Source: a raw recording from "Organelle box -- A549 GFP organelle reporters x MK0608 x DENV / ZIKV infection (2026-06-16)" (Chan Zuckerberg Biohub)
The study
Live A549 human lung adenocarcinoma cells carrying one GFP organelle marker and one mCherry virus reporter are filmed with or without dengue or Zika virus, with MK-0608 (an inhibitor of viral genome replication) or its solvent DMSO.

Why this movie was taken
It is one of 16 fields from the well given dengue virus and 30 uM MK-0608; other wells are infected with DMSO, or uninfected with either treatment. Fields of one well may overlap and are not independent replicates. Top left: GFP-SEC61B, endoplasmic reticulum (maximum projection, perhaps not the whole cell depth). Top right: label-free phase, one plane. Bottom left: mCherry pAL40, dengue infection sensor; from general knowledge, such sensors are anchored in the endoplasmic reticulum and move into the nucleus when cut by the viral protease. Bottom right: merge, GFP green, mCherry magenta. Spinning-disk confocal, 0.353 µm per pixel; four frames, 0, 6, 12 and 18 h after the first, which was a few hours after virus addition (dose not given). Cells can move, divide or detach unseen between frames. Fluorescence uses gamma 0.7 and fixed contrast; the brightest parts can saturate. Bleaching, drift and focus are uncorrected.

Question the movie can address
Where is the sensor signal in each cell, and do it, the endoplasmic reticulum marker or the cells change over 18 h with virus and drug present?

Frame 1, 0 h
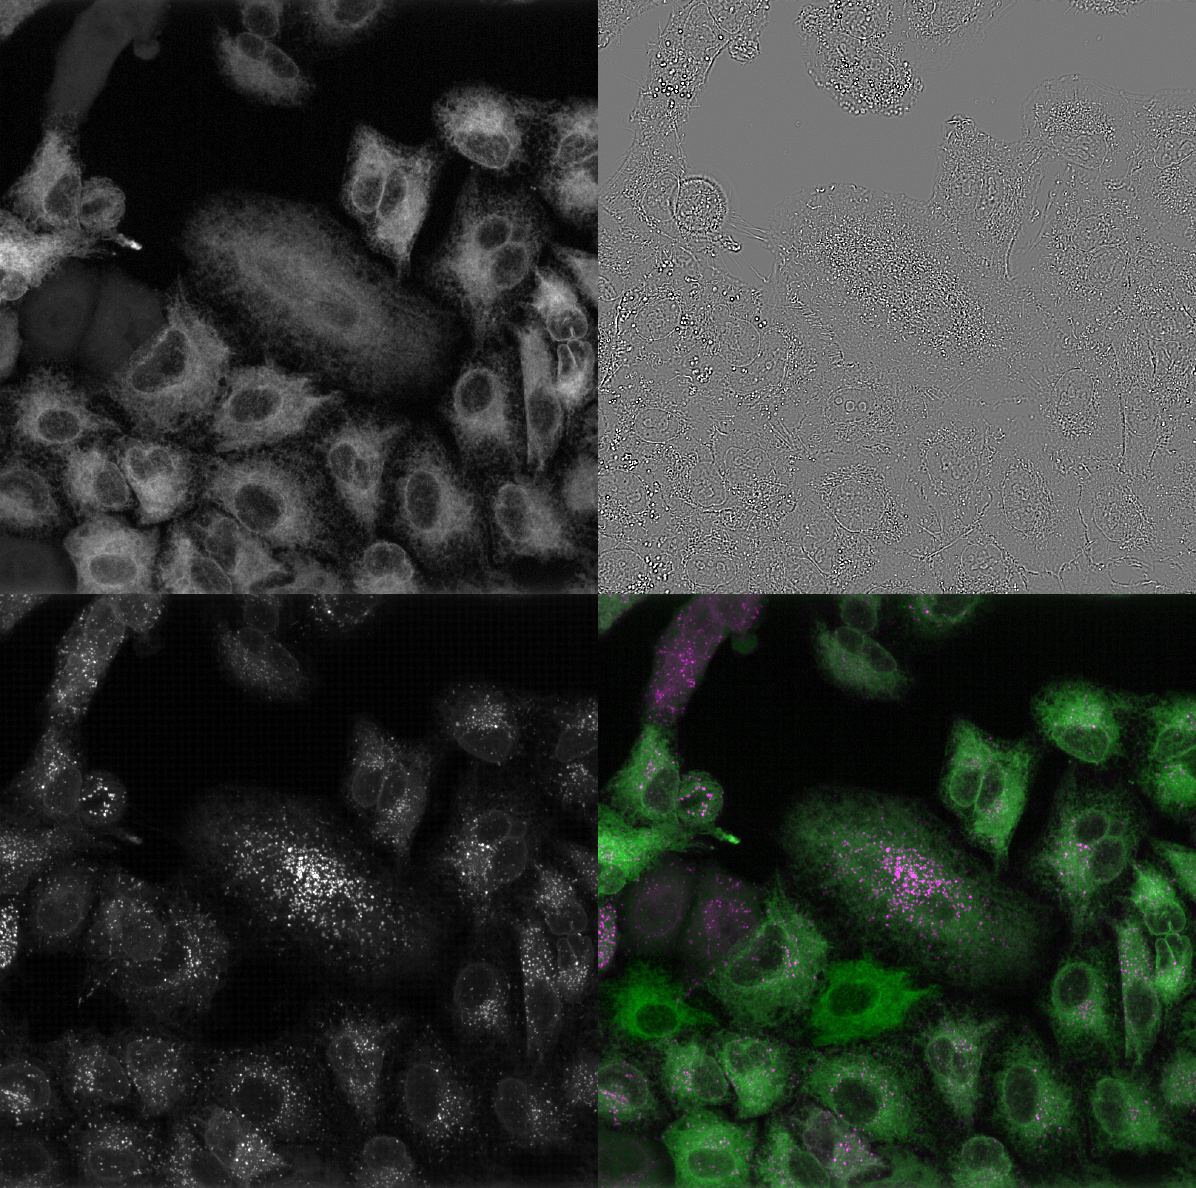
These A549 cells carry an endoplasmic reticulum (ER) that dengue virus would use as its factory. In other work, the incoming genome is translated at the ER, the NS2B-NS3 protease cuts the viral polyprotein there, and NS5 copies RNA in membrane pockets. MK-0608, a nucleoside analogue, should stop that copying but not entry or first translation, so the test is whether enough protease accumulates to release the ER-anchored sensor into nuclei.

The sensor now looks largely uncut: nuclei are mostly no brighter than the surrounding cytoplasm, and faint signal follows the cytoplasm and nuclear rims that SEC61B also outlines. A few hours after virus addition, this is expected with or without drug. The ER itself looks intact, dense around the nucleus and thinning to a lacy edge. Much of the sensor sits in bright puncta, most abundant in one giant, spread cell; these are probably lysosomes or aggregates holding acid-resistant mCherry, and do not by themselves report infection.

Expression is uneven. Two cells rich in SEC61B show almost no sensor, so they could not report infection, while a few others have sensor but little SEC61B. One cell is rounded, either dividing or dying; the rest are mostly spread and attached.

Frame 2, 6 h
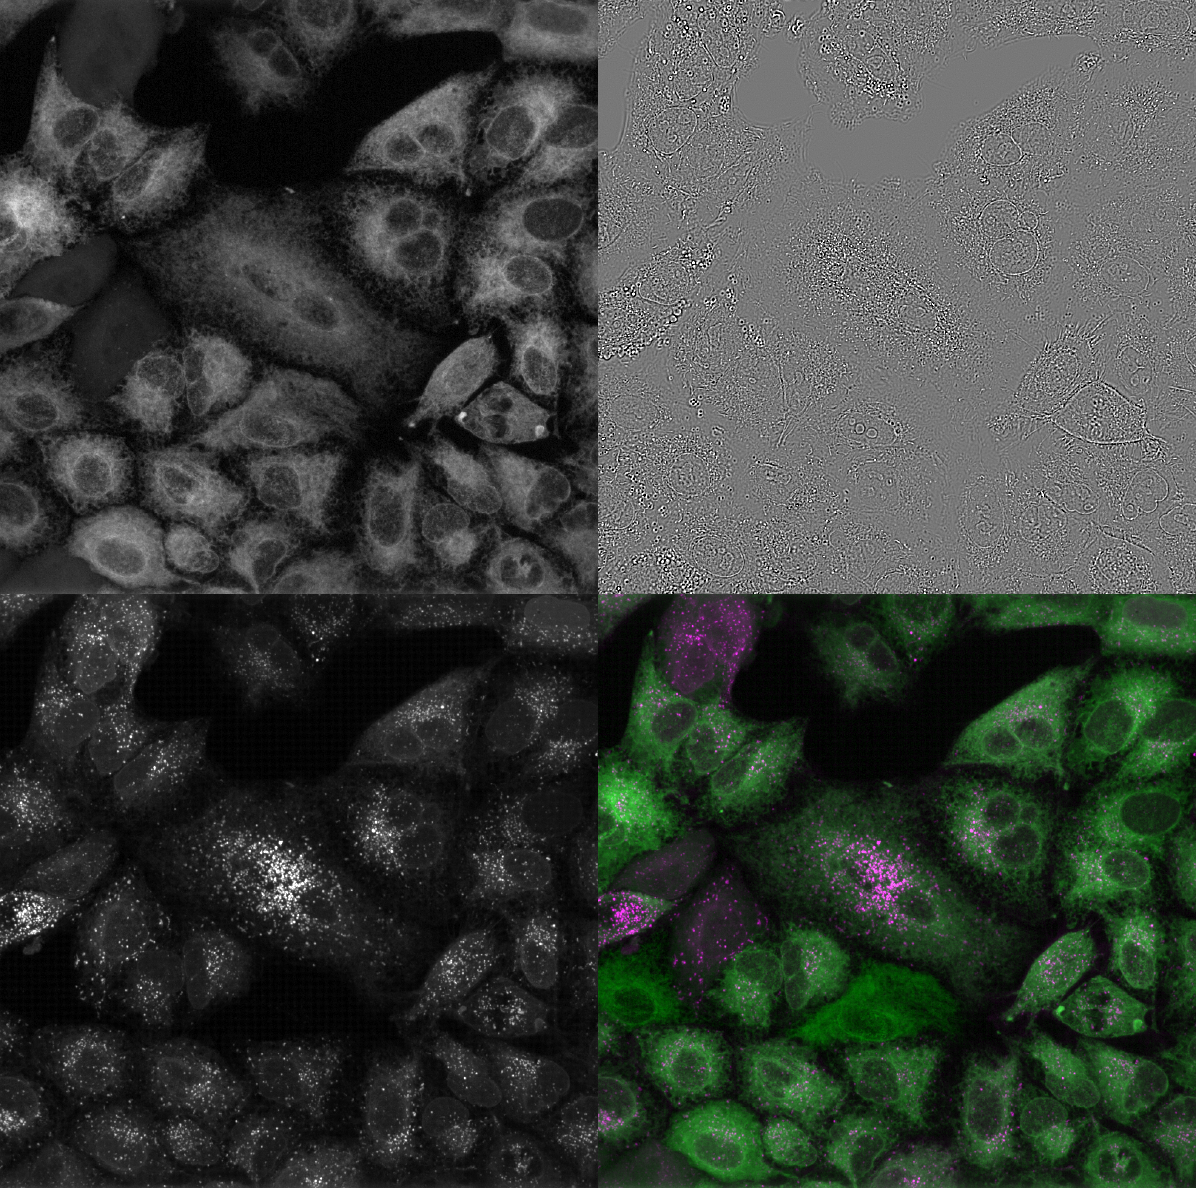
Dengue protease still has not released the sensor in nearly all of these cells. Six hours on, the sensor stays in perinuclear puncta and faint cytoplasm, with most nuclei little brighter than their surroundings. One cell at the upper edge, beyond the gap, has a smooth, sharply outlined nucleus brighter than most of its cytoplasm, so it is probably an early cleavage event; uneven expression is less likely. In other work without drug, a similar dengue reporter begins to enter nuclei about 8 h after infection (PMC9640912). In the vehicle-treated dengue fields checked at this time, about a dozen or more nuclei are already filled, so the near-absence here fits MK-0608 holding protease levels down, although some cells may never have been infected.

The cells remain active, spreading into the open space and dividing. A pair of smaller cells sits where one large cell was, probably its daughters. The giant cell now clearly shows two nuclei flanking its puncta, consistent with failed cytokinesis or fusion.

The ER stays reticular in most cells. One angular cell instead has two separate zones that exclude SEC61B, with no clear nuclear rim and the sensor puncta gathered around and between them. It is probably in late mitosis, its ER kept off two separating chromosome masses, rather than stressed by virus; the bright SEC61B blobs at its tips are unexplained.

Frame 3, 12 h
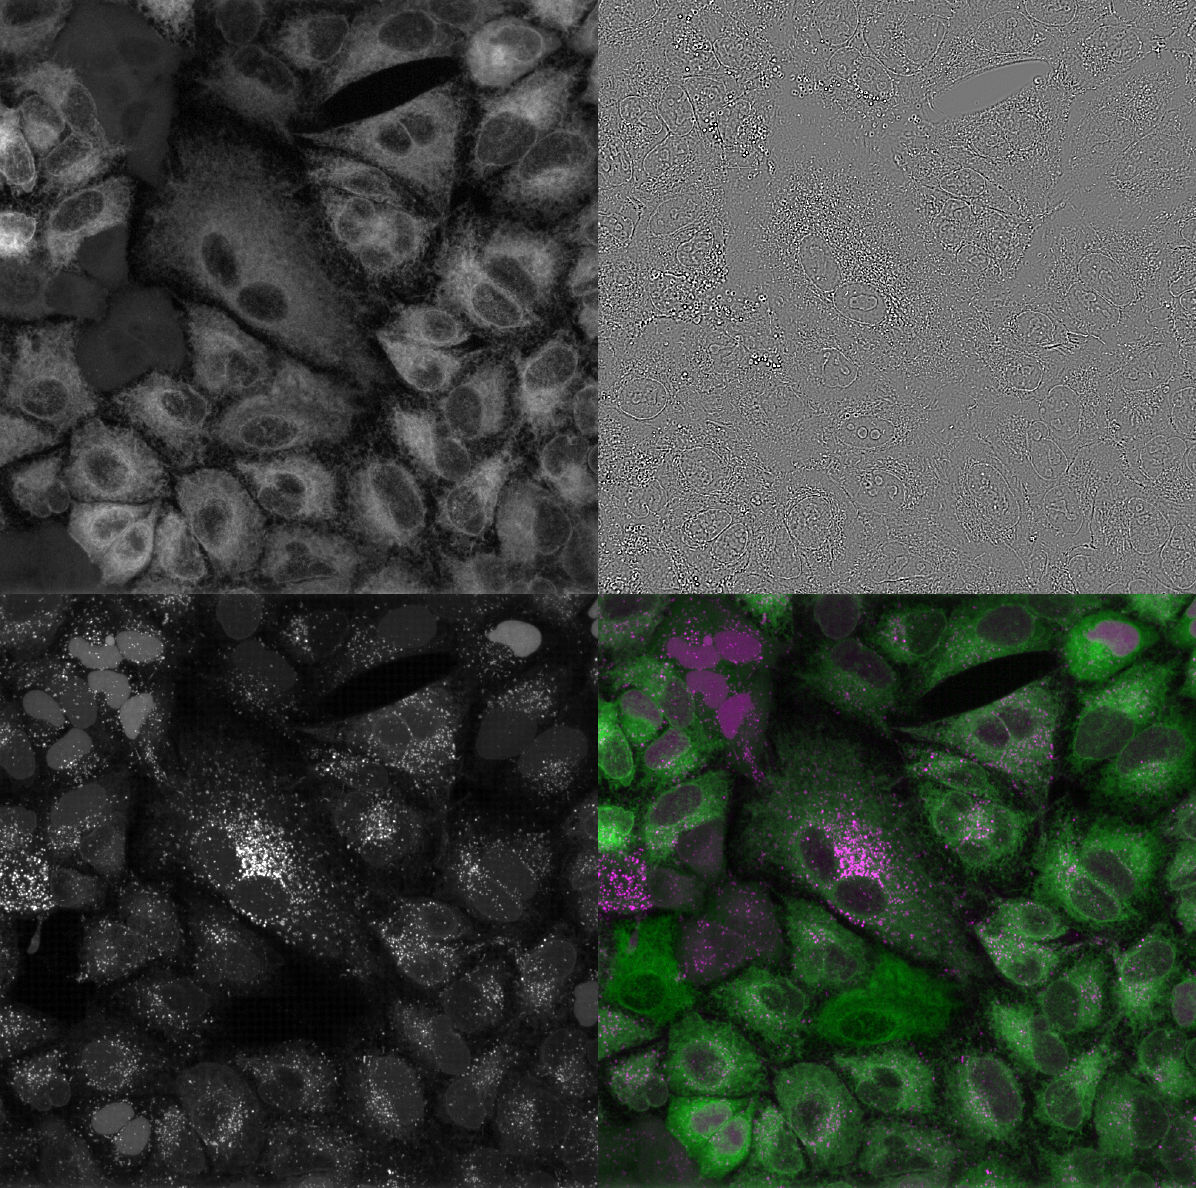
Dengue protease now appears active in a minority of cells despite MK-0608. The sensor fills a cluster of about four nuclei in the SEC61B-poor area at upper left, weaker nuclei beside it, one nucleus beyond the gap at upper right, another at the right edge, and a close pair at lower left, probably daughters of one SEC61B-rich cell: about ten nuclei in all. The upper-right cell may be the early candidate from 6 h. In the vehicle-treated dengue fields checked, almost every nucleus is filled by now, while the uninfected fields, with or without drug, show no such filling. The signal is therefore most probably viral, and the drug seems to slow its build-up. Whether the protease made here comes from slow, leaky replication or from incoming genomes alone is not shown.

In the upper-right cell, dense SEC61B presses into an indented nucleus, resembling the ER compaction known in flavivirus infection, where ER concentrates beside the nucleus with viral proteins and double-stranded RNA (PMC10754076). Other positive cells lack such an obvious change, whereas compact ER masses are already common in the vehicle-treated dengue fields.

Most nuclei, including both in the giant cell, remain unfilled. Cells have nearly closed the gap, so the layer is still healthy enough to spread. Two adjoining cells with intact nuclei now occupy the place of the angular cell seen at 6 h, as expected if it divided.

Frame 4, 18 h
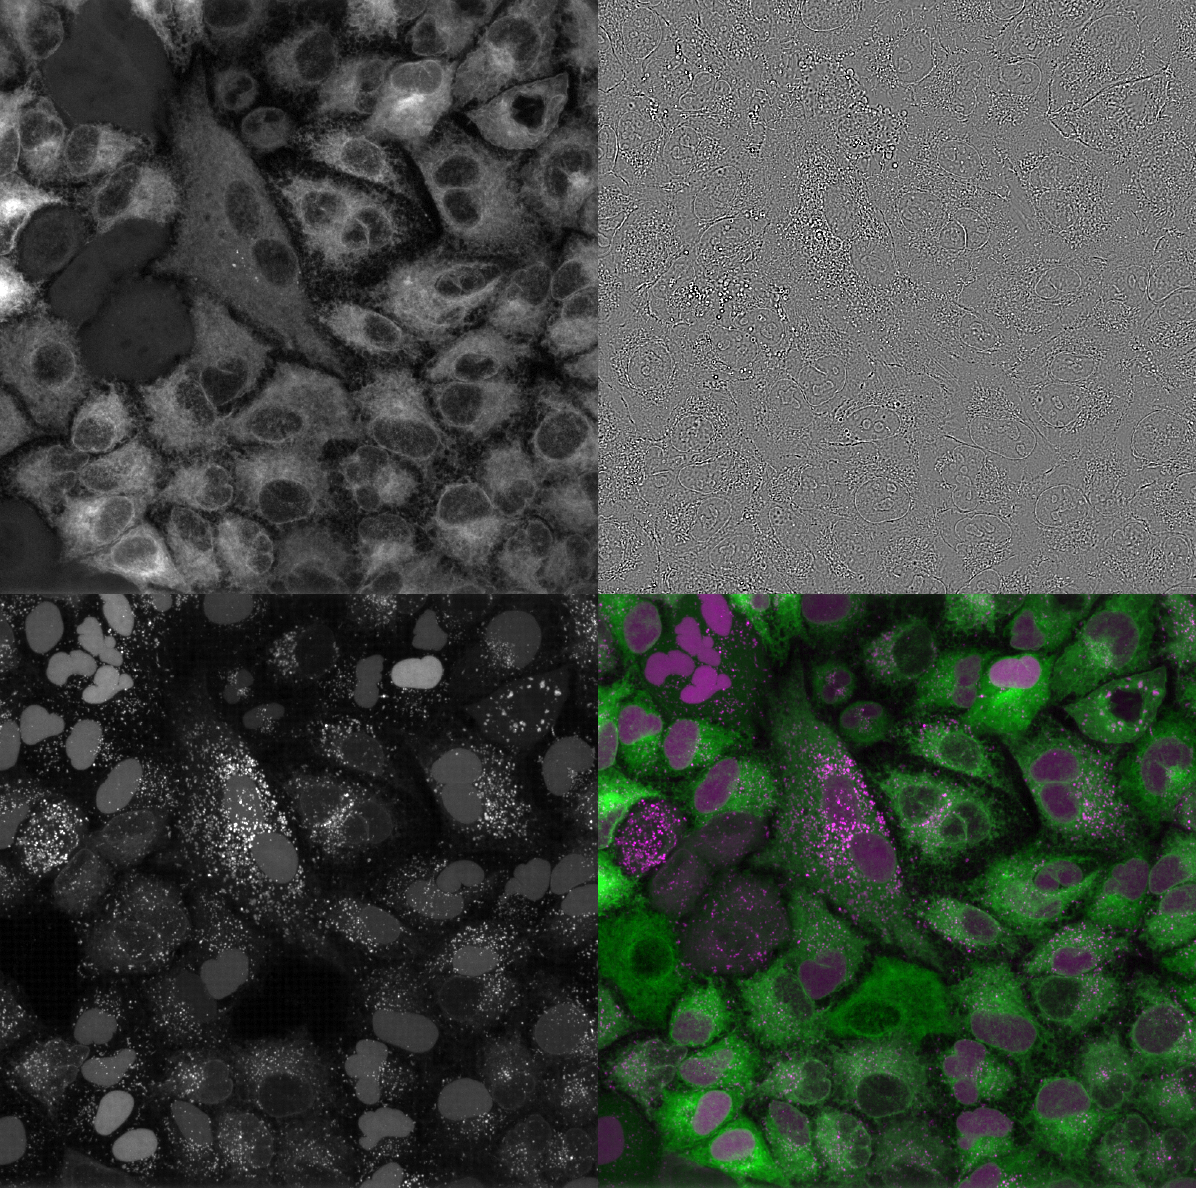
Dengue protease activity now seems widespread: sensor fills about two thirds of the readable nuclei, up from a minority at 12 h. New positives include both giant-cell nuclei, filled to similar levels, a binucleate cell to their right, and many cells below. Because positives appear across the field within 6 h, most probably come from initial infections passing a detection threshold rather than new rounds of spread. MK-0608 at this dose has not prevented this signal but has probably delayed it: the vehicle-treated dengue fields checked were nearly all filled six hours earlier and now have brighter nuclei. Uninfected fields stay unfilled, so non-viral cleavage is unlikely. Leaky replication and persistent translation of incoming genomes both remain possible.

The ER has changed far less than the sensor. Dense SEC61B sits against the bright upper-right nucleus and in a neighbour, but most positives keep a reticular ER. Vehicle-treated dengue fields instead carry about 40 compact ER masses each, against about two here, no more than without virus. ER compaction therefore probably needs more viral replication than sensor cleavage does. Several filled nuclei are indented or lobed, including the upper-left cluster, but some lobed nuclei also occur without virus.

Some sensor-expressing cells, such as the cluster beside the giant cell, remain unfilled. Cells have closed the gap. Two small rounded neighbours with filled nuclei are probably recent daughters, and an angular cell with a large SEC61B-free centre and sensor diffuse throughout is probably in mitosis, because dividing uninfected cells look similar.

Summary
Dengue uses the ER to translate its genome, and its NS2B-NS3 protease cuts viral polyprotein there. The sensor, probably ER-anchored, reports that protease by moving its mCherry into nuclei. MK-0608 should block genome copying, but not entry or first translation; in other work it halves flavivirus replication at about 5 to 15 uM (PMC4862633), below the 30 uM used here.

At 0 h the sensor looked mostly uncut: faint in cytoplasm and around nuclei, plus puncta that are probably lysosomal or aggregated. At 6 h this held, with one probable early positive. By 12 h about ten nuclei were filled, including the upper-left cluster, one upper-right cell and a lower-left pair. By 18 h about two thirds of the readable nuclei were filled, with varied brightness.

SEC61B stayed reticular in most cells. In the upper-right cell it was dense against the nucleus at 12 and 18 h. The layer closed its gap by 18 h, and cells that looked rounded or hollowed were probably dividing or newly divided. Spread-out timing probably reflects different cells crossing a detection threshold, although spread cannot be excluded.

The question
Largely answered for location and change. The sensor moves from cytoplasm and puncta (0 and 6 h) into nuclei of a minority (12 h) and then of about two thirds of the readable cells (18 h), while puncta persist. The ER marker changes less: most cells keep a reticular ER, with local compaction in a few positives (12 and 18 h). Cells spread, divide, and mostly survive.

Other wells add what this movie cannot show. In two vehicle-treated dengue fields, a dozen or more nuclei were filled at 6 h and nearly all by 12 h, with compact ER masses in most cells. In one uninfected field each with drug and vehicle, nuclei stayed unfilled. A second drug-treated dengue field resembles this one. MK-0608 therefore probably delayed protease build-up by roughly 6 h and strongly limited ER compaction without preventing infection, although this rests on few fields from one well per condition. Whether leaky replication or incoming-genome translation made the protease is unknown. Six-hour gaps limit cell tracking, and sensor-poor cells cannot report.

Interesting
1. Filled nuclei cluster within one SEC61B-poor area at upper left, about equally bright at 12 h and strikingly lobed by 18 h. This may be one multinucleate cell whose nuclei share cleaved sensor; crowded separate cells are possible. The clustering is clear, but the shared cytoplasm is uncertain. A membrane stain and minute-scale imaging would test it.

2. Sensor release and ER compaction come apart under MK-0608. At 18 h most nuclei are filled, yet compact ER masses are as rare as without virus, while vehicle-treated dengue fields have about 40 each. Compaction may need replication itself, or more viral protein, or only more time. The difference is clear in these fields; the cause is not. Longer imaging, with staining for NS3 and double-stranded RNA, would separate these.

3. Some sensor-expressing cells, including the two SEC61B-poor cells left of the giant cell, stay unfilled beside positive neighbours. They may have escaped infection, received less virus, or express too little sensor. That they are unfilled is fairly sure; the cause is not. Staining the same cells for viral RNA and NS3 after imaging, across virus doses, would separate these.

